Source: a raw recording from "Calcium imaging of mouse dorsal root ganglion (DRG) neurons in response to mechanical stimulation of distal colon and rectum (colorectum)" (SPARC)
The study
The authors record mouse dorsal root ganglia (DRG) ex vivo, still connected to the distal colon and rectum (colorectum), to characterise which sensory neurons respond to mechanical and chemical stimuli there and where they lie.

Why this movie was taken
It is one of many recordings covering ganglia from T12 to S1. This is L5 of a male, 20.7 weeks, zymosan group. VGLUT2 neurons express GCaMP6f (brighter when calcium rises). The file name suggests graded colorectal distension (15 to 60 mmHg); onset times are not recorded. Only a small share of a ganglion's neurons serve the colon. Top: widefield fluorescence, reduced in size. Bottom: same field, aligned, each spot's rise over baseline relative to its surroundings (black none, white 4%), lightly smoothed in space and time; field-wide changes are hidden, and focus shifts, movement or debris can light it up. Rings or crescents there are probably dust. One contrast for the whole movie. One frame in 12 of 2100 kept, so brief events can be missed; 175 frames, about 35 s, timed from this mouse's other recordings. Scale not recorded. Not chosen for its content; may be uneventful.

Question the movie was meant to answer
Do any neurons in this ganglion change calcium during the recording, and if so which, when and for how long?

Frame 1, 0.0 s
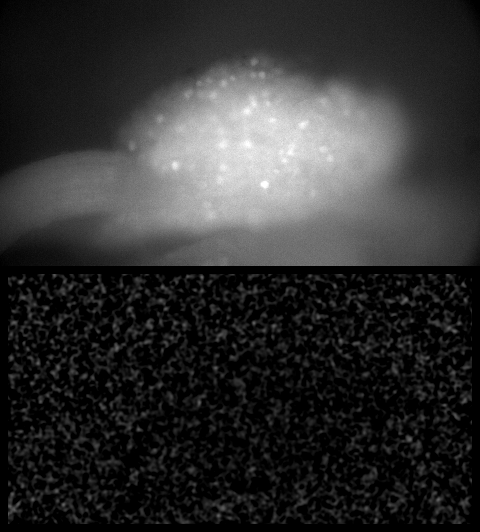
This L5 ganglion holds the cell bodies of pseudounipolar sensory neurons, each with one axon branch reaching peripheral tissue and another entering the spinal cord. A few dozen VGLUT2-lineage somata stand out as bright round spots over a diffuse glow, probably GCaMP6f in deeper, out-of-focus cells and axons, and a paler trunk, probably root or spinal nerve, leaves one end of the ganglion.

When the colorectum is stretched, mechanosensitive channels in colonic endings depolarise the axon. Spikes that invade the soma open voltage-gated calcium channels, and GCaMP6f brightens within a fraction of a second, then fades as calcium is pumped out or buffered. The presumed graded distension tests which cells do this, and whether higher pressures recruit more of them; zymosan, an inflammatory agent, may have sensitised the endings. In mice, colonic afferents concentrate in thoracolumbar and lumbosacral ganglia, with L5 usually contributing few, so sparse responses or none would be unsurprising.

For now the neurons appear to be at rest: the relative-change map shows only fine speckle across ganglion and background alike, with no soma-sized rise. The brightest somata are therefore not necessarily firing; their steady signal could reflect more indicator, higher resting calcium or a shallower position.

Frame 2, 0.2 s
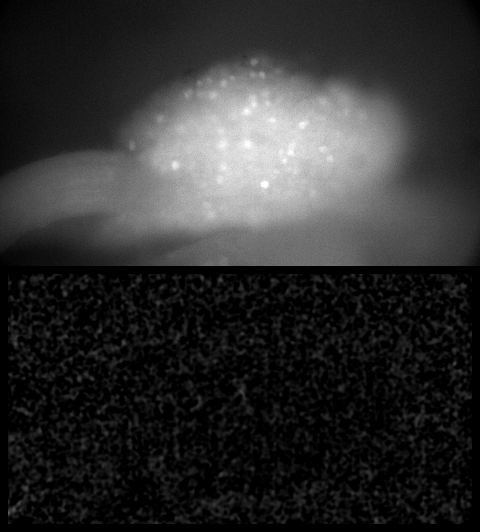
The L5 neurons stay at rest over this fifth of a second. The same somata keep the same relative brightness, and none shows a compact rise in the change map, where the speckle is slightly fainter than before and no stronger over the ganglion than over the cell-free background. A faint streak where the nerve trunk meets the edge of the field has no soma there to explain it, and is more likely an optical or edge effect than axonal calcium.

GCaMP6f responds fast enough that a neuron starting a vigorous burst would probably have begun to brighten by now. Even single spikes need not be invisible: in published recordings from this type of preparation each spike in a DRG soma usually raised GCaMP6f by more than 3%, and the signal took one to two seconds to fade [PMC6513768]. A spike in a sharp, well-labelled cell should therefore show, while one in a deep or weakly labelled cell could still be lost in the out-of-focus glow. The ganglion has not moved, so nothing suggests that the colon has yet been stretched.

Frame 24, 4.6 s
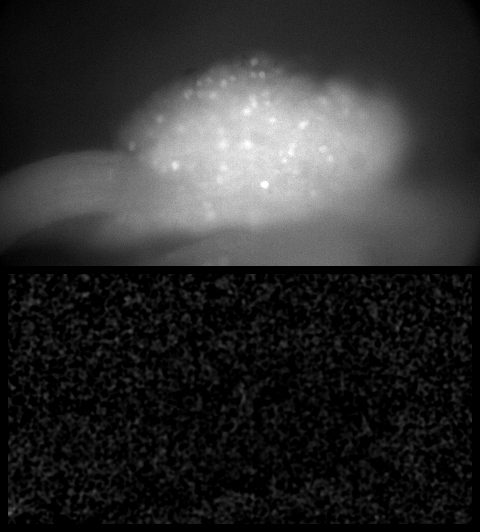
The L5 neurons remain quiet through these 4.4 s: no soma shows a compact rise that builds and then fades, and the bright cells keep their relative brightness. One small source beside a pair of pale somata near the lower margin dims by about 1.5% relative to its surroundings, most of it in the first two seconds, as a small neuron or axon would if it had been active before the recording began; a settling focus could do the same. A faint, thin, curved mark among the central somata recurs in the change map, narrower than a cell body and never growing, so dust on the optics or a cell edge explains it better than calcium entry.

This longer silence says more than the first fraction of a second did. A slowly adapting stretch-sensitive afferent, firing throughout a distension step, would accumulate somatic calcium over seconds and should stand out by now. The ganglion also stays still to within a small fraction of a soma diameter, which suggests that nothing is yet pulling on the nerve and that this is a pre-stimulus baseline. Activity in deeper, blurred cells could still go undetected.

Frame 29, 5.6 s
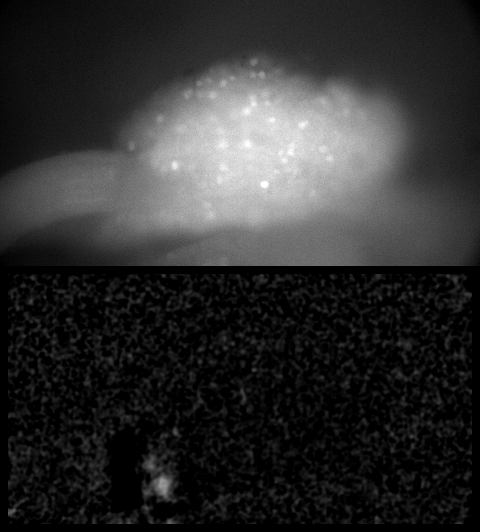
The in-focus L5 neurons still show no calcium response, but the ganglion begins to move, probably because the first distension step has started to pull on the nerve. From about 5.2 to 5.4 s the somata start to slide together by a small fraction of a cell diameter, and at the same moment neighbouring areas of relative gain and loss appear where the trunk joins the ganglion, with the gain on the ganglion side and the loss toward the trunk. The gain is irregular, broader than a single cell body and has no distinct soma beneath it.

The same slide starts within about 0.2 s of this time in a second distension recording from this ganglion, which favours a programmed stimulus over a chance shift. Calcium entering a neuron should give a soma-shaped rise, whereas a one-sided gain beside a dark tissue fold suggests that tissue, or something out of focus over it, is shifting. The loss alone proves little, since comparing each spot with its surroundings can darken the area beside a bright patch, and calcium in a deep, blurred cell is not ruled out.

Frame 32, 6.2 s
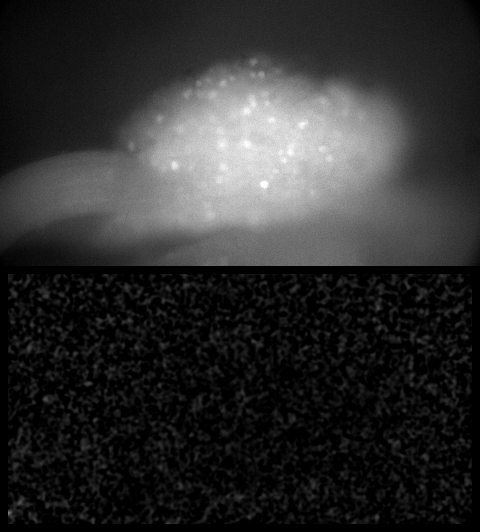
The disturbance where the trunk meets the ganglion dies away, and no in-focus L5 neuron is seen to respond. The paired gain and loss hold through 5.8 s, weaken together by 6.0 s and are gone at 6.2 s. The somata do not slide back, however: they have moved a little further and come to rest at a new position, somewhat less than a tenth of a cell diameter from the old one. The disturbance therefore marks the transition itself, as tissue near the junction shifts and settles, while the pull on the nerve seems to be maintained.

That is what a held pressure step in the attached colon would do, although the pressure itself is not recorded. The timing alone would not exclude calcium, since a GCaMP6f transient can also fade within a second or two, but the irregular shape and lack of a soma argue against it.

The somata keep their relative brightness, and none lights up during or just after the movement. If this is the lowest distension pressure, it evokes no detectable firing in these cells so far.

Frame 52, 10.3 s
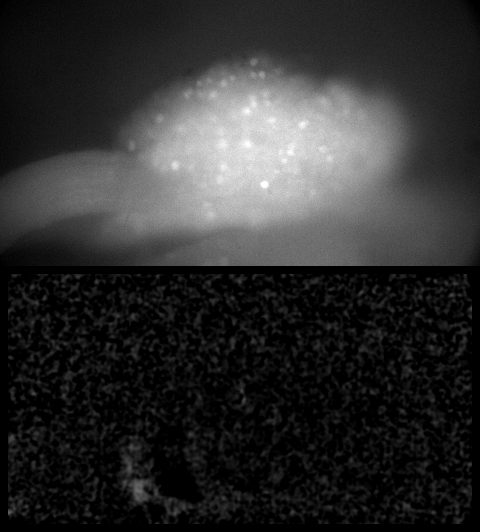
Most in-focus L5 neurons stay silent for another four seconds, but a small round source in the middle of the trunk-side half of the ganglion brightens briefly. It appears at about 8.7 s, peaks near 9 s and is gone by 9.5 s, a weak rise of some 2% over its surroundings that a spike or two in a small or deep neuron could produce. One faint event of this size is only suggestive.

By 10.3 s the trunk junction is disturbed again, but with its sides exchanged: the gain now lies toward the trunk and the loss toward the ganglion. At the same moment the somata, which had held their displaced position for nearly five seconds, start sliding back. A reversed pattern with a reversed movement is what tissue being released should give, and does not look like a second burst from the same hidden neurons.

A hold of about five seconds fits the distension steps used in published work with this preparation [PMC6513768], so the first step has probably ended. The faint curved mark among the central somata is probably dust. No bright soma responded during the step.

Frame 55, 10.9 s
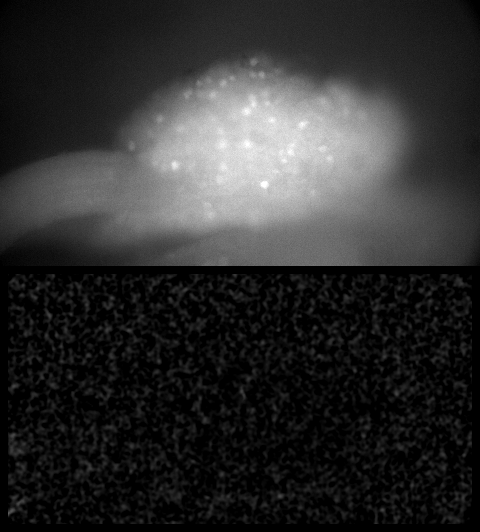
The trunk junction settles as the ganglion finishes sliding back, with the bright L5 somata still at rest. The paired gain and loss are still strong at 10.5 s, drop to a trace by 10.7 s and are gone at 10.9 s, so this episode, like the first, lasts no more than about a second, and the somata end close to where they started.

The fall is steep, mostly within 0.2 s. Published GCaMP6f signals in DRG somata took one to two seconds to return to baseline [PMC6513768], because calcium entering through the surface must be cleared from a large volume. A sudden joint return therefore fits tissue springing back better than neurons recovering, although frame spacing and smoothing keep this from being decisive.

Two small traces emerge by 10.7 to 10.9 s, one beside the pale somata near the lower margin and one at the site that brightened near 9 s. Both are still at the edge of the noise. If they are neurons, they are not being driven by the colon wall as it stretches, since the pull on the nerve has just been released.

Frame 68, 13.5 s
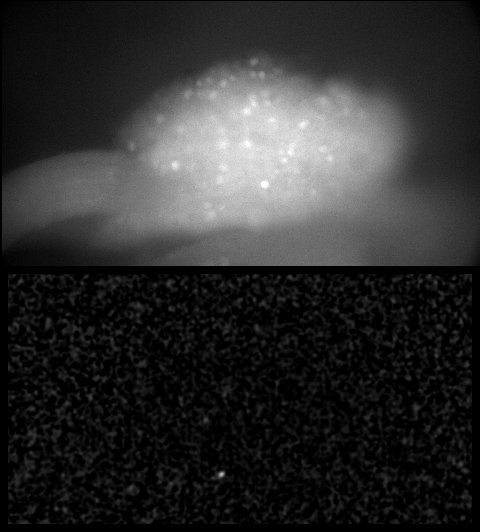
Two small sources in the ganglion now brighten, the first clear candidates for calcium entry. One lies near the lower margin beside a pair of pale somata. It is faint at 11.3 s, stays in place and strengthens unevenly to its brightest at 13.5 s, as calcium accumulating during sustained firing could. Yet the fluorescence view shows a short, thin streak there, about half the width of the neighbouring somata, with no distinct cell body. It could be a small neuron, a piece of axon or a lodged particle; a gradual fade in place would favour calcium, while drift or abrupt loss would favour debris.

The second source, higher in the ganglion, peaks at 11.5 s, is lost by 12.1 s and returns more weakly near 13.2 s. Each rise and fall takes about a second, as a brief burst would, and it is round and fixed, but smaller than a typical soma.

At 12.1 s the trunk junction is disturbed with the gain on the ganglion side, and by 12.9 s the somata have slid about a quarter of a cell diameter and stopped, further than before. A second, higher distension step has probably begun. Both sources were already active before it, so stretch did not start them. The other bright somata remain quiet.

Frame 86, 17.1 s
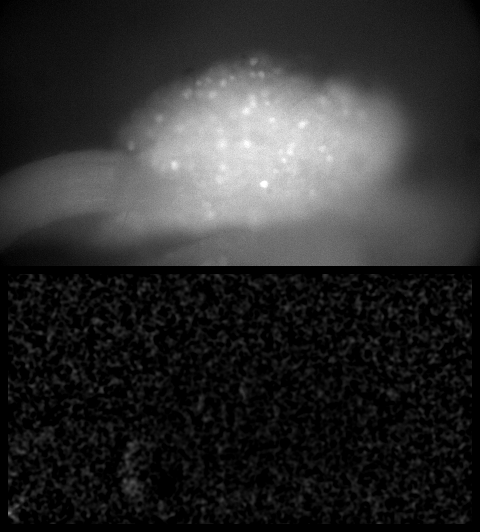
The candidate near the lower margin fades in place, as a neuron or axon would if it fired for several seconds and then cleared its calcium. It holds, with some flicker, through 15.5 s, weakens after that and is barely above noise by 16.9 to 17.1 s, about six seconds after it appeared. The lack of drift counts against free-floating debris, but its thin streak disappears with it and leaves no cell body, so a particle moving out of focus is still possible.

The source higher up brightens twice more in the same place, near 15.1 and 16.2 s. With the events at about 9, 11.5 and 13.2 s this makes a run of brief bouts one to three seconds apart, more convincing as intermittent firing of one small or deep neuron than any one of them was alone.

The ganglion holds its displaced position until about 16.7 s and then slides back, and at 17.1 s the trunk junction shows the weak reversed pattern, with gain toward the trunk. The probable second pressure step has ended after about four and a half seconds. The bright somata stay quiet throughout it, and neither small source follows its start.

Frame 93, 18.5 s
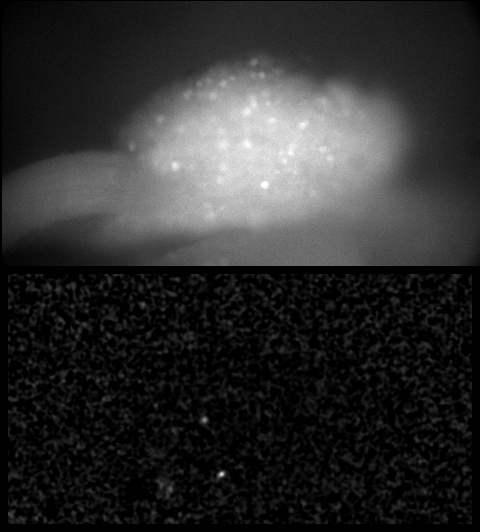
The lower-margin candidate returns at the same place beside the pair of pale somata, making repeated activity in one small neuron or axon more plausible. It is barely detectable at 17.1 s and strengthens to its brightest so far at 18.5 s, a rise of just over a second that calcium accumulating during repetitive firing could produce. This return weakens my suggestion of a particle leaving focus, though one stuck to moving tissue could reappear too. The fluorescence view again shows only a short, narrow streak, not a cell body.

The rounder source higher up emerges at 18.1 to 18.3 s and is clear at 18.5 s, again without an obvious soma. At 18.5 s the ganglion is sliding once more and a faint gain reappears on the ganglion side of the trunk junction, so a third pressure step is probably beginning. The lower source was rising for about a second before this, while the ganglion lay still near its starting position, so the step did not start it. The upper source rises close enough to the step that stretch could have contributed, but so could movement, and its earlier bouts came without a new step. The bright somata stay quiet.

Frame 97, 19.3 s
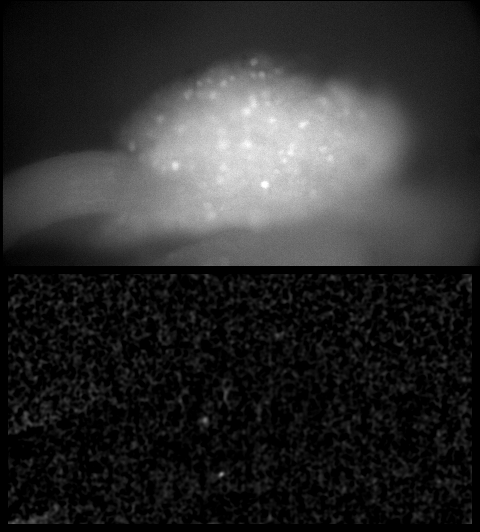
The upper spot now makes its clearest rise and fall so far, which strengthens the case that a small or slightly deep L5 neuron fired a brief burst. It brightens through 18.7 s, peaks around 18.9 s at about 4% over its surroundings, and has lost roughly a third of its signal by 19.3 s, staying round and fixed in place. A rise within a second followed by a slower fall is the expected shape for GCaMP6f as calcium entry stops and the cell clears the load, although no distinct soma is visible there.

The lower-margin spot is brightest at 18.7 s and declines slightly ahead of the upper one. Its narrow streak also fades without revealing a cell body, so its identity stays open.

By 18.9 s the ganglion has stopped about a third of a cell diameter from its starting position, further than in either earlier step, and stays there. The curved marks among the central somata and the faint bands along the trunk hold at a steady level, as expected of displaced dust and edges, while both spots fade. The spots therefore do not simply mirror the movement, though the sudden pull could have triggered or modified the upper one. The bright somata stay quiet during this third, presumably stronger stretch.

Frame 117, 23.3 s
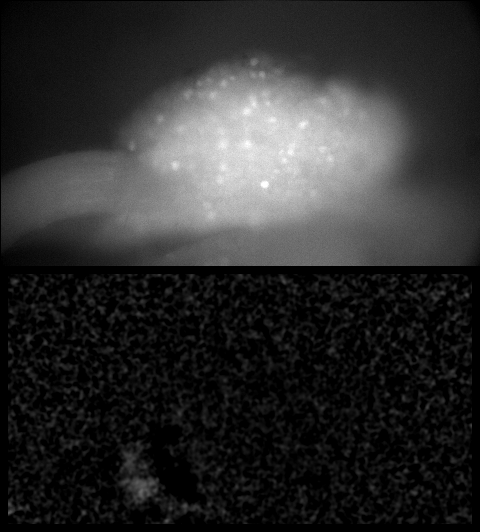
The two candidate spots subside unevenly while the stretch is probably held, and no in-focus L5 soma takes over. The upper spot falls to near background by 20.3 s, then brightens once more at about 22.1 to 22.5 s in exactly the same place before fading within a second. Another bout at the same place supports a small neuron firing in brief, irregular bouts. The lower spot weakens by 20.3 s, recovers partly at 20.9 to 21.5 s and is gone by about 22.5 s, a flicker that ongoing firing or an unstable small structure could equally give.

The ganglion keeps its displaced position until about 23.1 s and then slides back. At 23.3 s a broad gain appears on the trunk side of the junction beside a large loss on the ganglion side, the same reversed pattern as when the earlier steps ended. The curved marks among the central somata last as long as the displacement and vanish with it, as dust on the optics would once the images are aligned to the tissue.

The bouts of the two spots keep neither to the beginning nor to the end of this step, so they look more like ongoing activity than a colonic stretch response. Movement can alter such small signals, so the calcium reading stays tentative.

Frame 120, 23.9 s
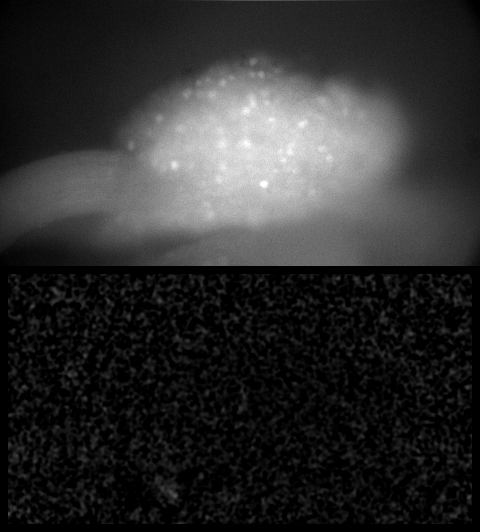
The L5 neurons stay at rest while the trunk junction settles after the probable end of the third step. The broad gain and adjacent loss are still strong at 23.5 s and essentially gone by 23.7 s. Such a steep, joint collapse over a wide area again fits tissue or overlying material moving back better than many neurons clearing calcium in step. At 23.9 s a weak, irregular gain appears closer to the ganglion, about where the loss had been, with no soma beneath it; this suggests a further small shift rather than the recruitment of a cell.

The ganglion has nearly returned, and drifts only slightly further toward its starting position over these 0.6 s, leaving a residual shift of about a tenth of a cell diameter. The tissue attached to it may be slow to recover its length after the pull. Neither candidate spot reappears. No in-focus soma shows detectable calcium entry on release, so there is no sign of cells that respond when the colon is unloaded.

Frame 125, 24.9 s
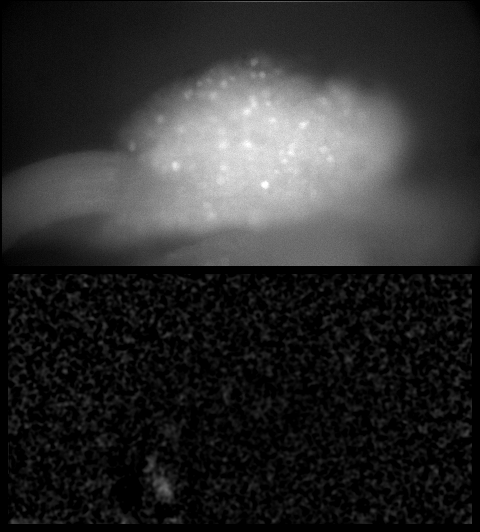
The in-focus L5 neurons remain at rest, and the one clear change is again where the trunk joins the ganglion. The weak gain there lasts through 24.1 s, fades at 24.3 s and is faint at 24.5 and 24.7 s. By 24.9 s a stronger, elongated gain has returned on the ganglion side, beside a loss toward the trunk, while the somata begin another rapid slide in the same direction as at 5.4, 12.3 and 18.5 s. A fourth distension step is probably starting, about two seconds after the third was released.

GCaMP6f can rise within 0.2 s, so speed alone does not exclude firing, but the patch is broader than a soma, irregular and has no cell body beneath it. Its side has matched the direction of movement each time, with gain toward the ganglion at the pull and toward the trunk at the release, so shifting tissue remains the better explanation. Neither candidate spot returns, and no soma has brightened yet.

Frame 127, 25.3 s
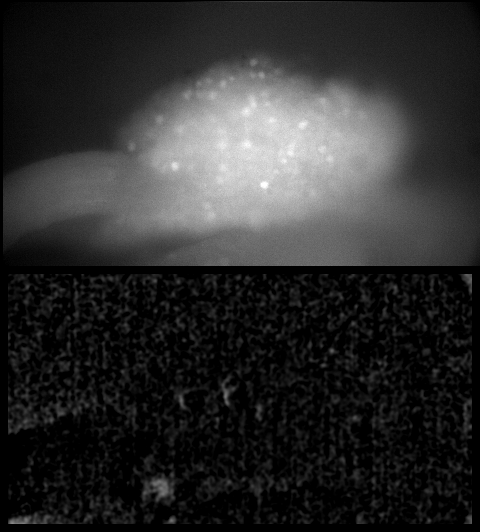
The ganglion is pulled further than at any earlier moment, and no in-focus L5 neuron yet shows a calcium rise. By 25.3 s the somata lie about 40% of a cell diameter from their starting position, which suggests that this is the highest distension pressure. Thin crescents appear among the central somata by 25.1 s, along with a band of gain bordering the trunk's upper edge and a loss within the trunk, and faint vertical striping and a bright field corner join them at 25.3 s. Dust, striping and corner shading belong to the optics or camera, so their displacement in the aligned map is what a sliding ganglion should give. The trunk may have moved differently from the ganglion, which would explain its edge.

The patch at the trunk junction is brightest at 25.1 s and smaller and more compact at 25.3 s. It still lacks a soma, and its changing outline suits shifting tissue better than calcium clearing from a fixed cell, though a deep neuron is not excluded.

The bright somata keep their relative brightness, so the onset of this strong pull is not accompanied by detectable firing in them.

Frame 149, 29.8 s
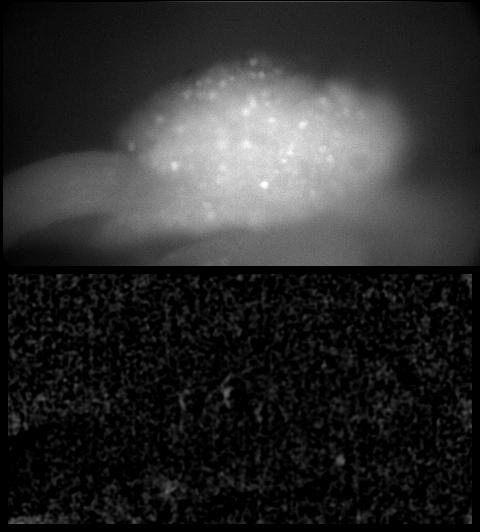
A small L5 neuron toward the end of the ganglion away from the trunk may be firing in response to the strongest stretch: a compact, round, soma-sized rise builds there while the ganglion is held at its greatest displacement. It is detectable from about 25.7 s, half a second or so after the pull began, strengthens to a clear spot by 27.4 s, is brightest near 28.5 s at roughly 2.5% over its surroundings, and is still there at 29.8 s. The site was flat during all three smaller displacements, so a neuron with a high threshold would fit; in published recordings the few colorectal afferents found in L5 were all high-threshold muscular afferents [PMC6513768]. No distinct cell body is visible there, so it could be deep.

Movement must be considered, because the rise coincides with the largest displacement. The crescents and trunk-edge band jump to their full level at once and then stay level, whereas this spot builds over about two seconds and has no paired dark edge, which favours calcium. The same site did not light up in a second distension recording of this ganglion with an equal displacement. That argues against a pure movement effect but also means the response was not repeated there, possibly because the focal plane differed. A faint ring nearby at 29.0 s is probably dust. The bright somata stay quiet.

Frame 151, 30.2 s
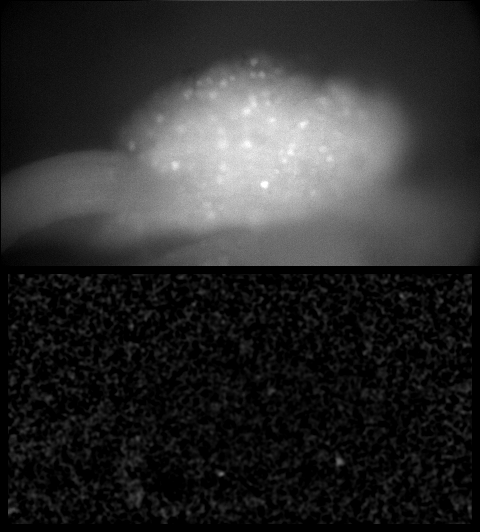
The small source toward the end of the ganglion away from the trunk stays bright while the preparation returns to place, which strengthens the case that a small or deep L5 neuron is holding raised calcium. The probable fourth step ends at about 29.8 to 30.0 s: the ganglion slides back, and the central crescents, the striping and the ganglion-side patch at the trunk junction largely disappear. The compact rise nevertheless keeps nearly all its strength at 30.0 and 30.2 s. Dust displaced by alignment should have gone with the other artefacts, so the source probably belongs to the tissue. Calcium takes longer to clear than tissue takes to spring back, so a short lag after release is expected of a neuron that fired during the stretch, although no cell body is distinct there and a particle stuck to the ganglion remains possible.

The candidate beside the pale somata also returns, just detectable at 30.0 s and clearer at 30.2 s. Its reappearance as the displacement ends could mean renewed firing or a small structure coming back into focus. A faint, diffuse gain on the trunk side of the junction at 30.2 s fits another release. The bright somata stay quiet.

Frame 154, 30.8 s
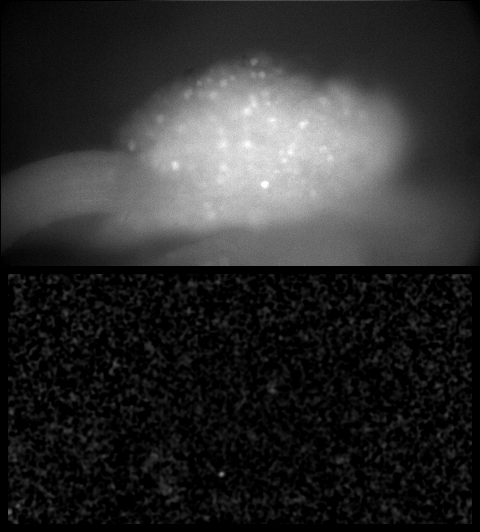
The small source toward the end of the ganglion away from the trunk now loses its signal, as a hidden L5 neuron would if spiking stopped when the colon was released and calcium was pumped out. It dims through 30.4 and 30.6 s and is only a diffuse trace at 30.8 s, about a second after the release. Published GCaMP6f signals in DRG somata returned to baseline within one to two seconds [PMC6513768], so this fade is about as fast as expected. Tissue slowly settling back into place could still contribute.

The candidate beside the pale somata follows the opposite course, staying fixed and tightening into a small, bright point by 30.4 to 30.8 s, although no stretch is now pulling the ganglion. If it is a neuron, its activity is not set by distension. It is narrower than the neighbouring somata, so an axon or attached particle fits equally well.

A faint central rise, at the edge of a small visible soma rather than filling it, changes little and is too weak to call firing. The trunk junction shows only weak, shifting patches, and the brightest somata stay quiet.

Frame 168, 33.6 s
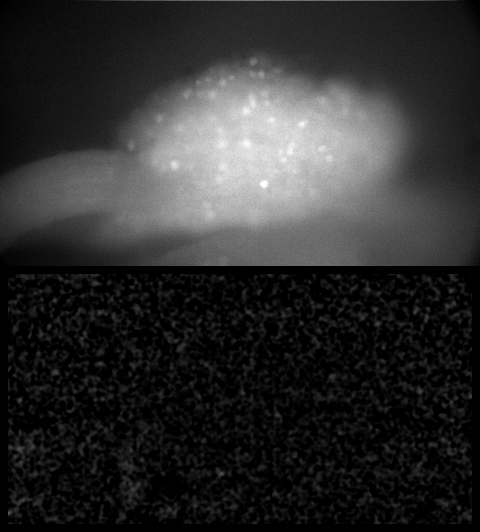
The candidate beside the pale somata loses about half its signal, and no other L5 source takes over. It dips at 31.2 s, is bright again at 31.8 s, drops by 32.2 s and then holds as a weak trace through 33.6 s, still above the level it had before 10 s. A small neuron or axon that fired again around 31.8 s and then cleared part of its calcium could do this, because small volumes empty quickly. A narrow particle wavering in focus would flicker the same way, and no cell body is visible there. This activity comes after the probable last step has been released, so the stretch does not explain it.

The faint rise at the edge of a central soma strengthens slightly to about 31.4 s and is nearly lost by 32.2 s, too small and too narrow to be good evidence of firing. The source toward the far end fades to background by about 31.8 s and does not return, completing a single rise and fall confined to the strongest displacement and the two seconds after it. The trunk junction varies only weakly, and the ganglion is almost back in place. The bright somata stay quiet, giving no sign that distension recruited them.

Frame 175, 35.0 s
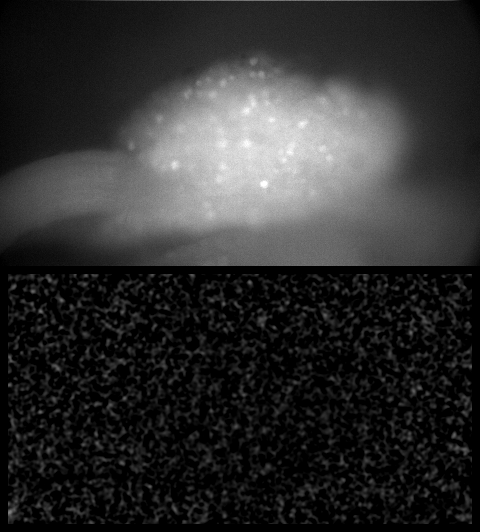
The L5 ganglion ends the recording with its in-focus neurons at rest. The candidate beside the pale somata makes one last weak showing: its trace tightens slightly by 33.8 s, holds as a tiny point through 34.2 s, fades at 34.6 s and is close to noise by 34.8 s. A small neuron or axon clearing calcium could do this, but so could a narrow particle wavering in focus. The ganglion drifts back the last small distance as the tissue settles. The stronger speckle at 35.0 s covers cell-free background too, so it is noise, perhaps from less averaging at the movie's end, and not widespread firing.

Across the movie, no clearly visible soma showed a convincing calcium rise. The ganglion was pulled and released four times, each pull larger than the last, which probably marks the four distension steps. Only one small source, toward the end away from the trunk, rose and fell with one of these, the strongest. Two others flickered without regard to the steps. This suits L5's sparse colonic supply, but hidden cells and the absence of a recorded pressure trace leave even the best candidate unproven.

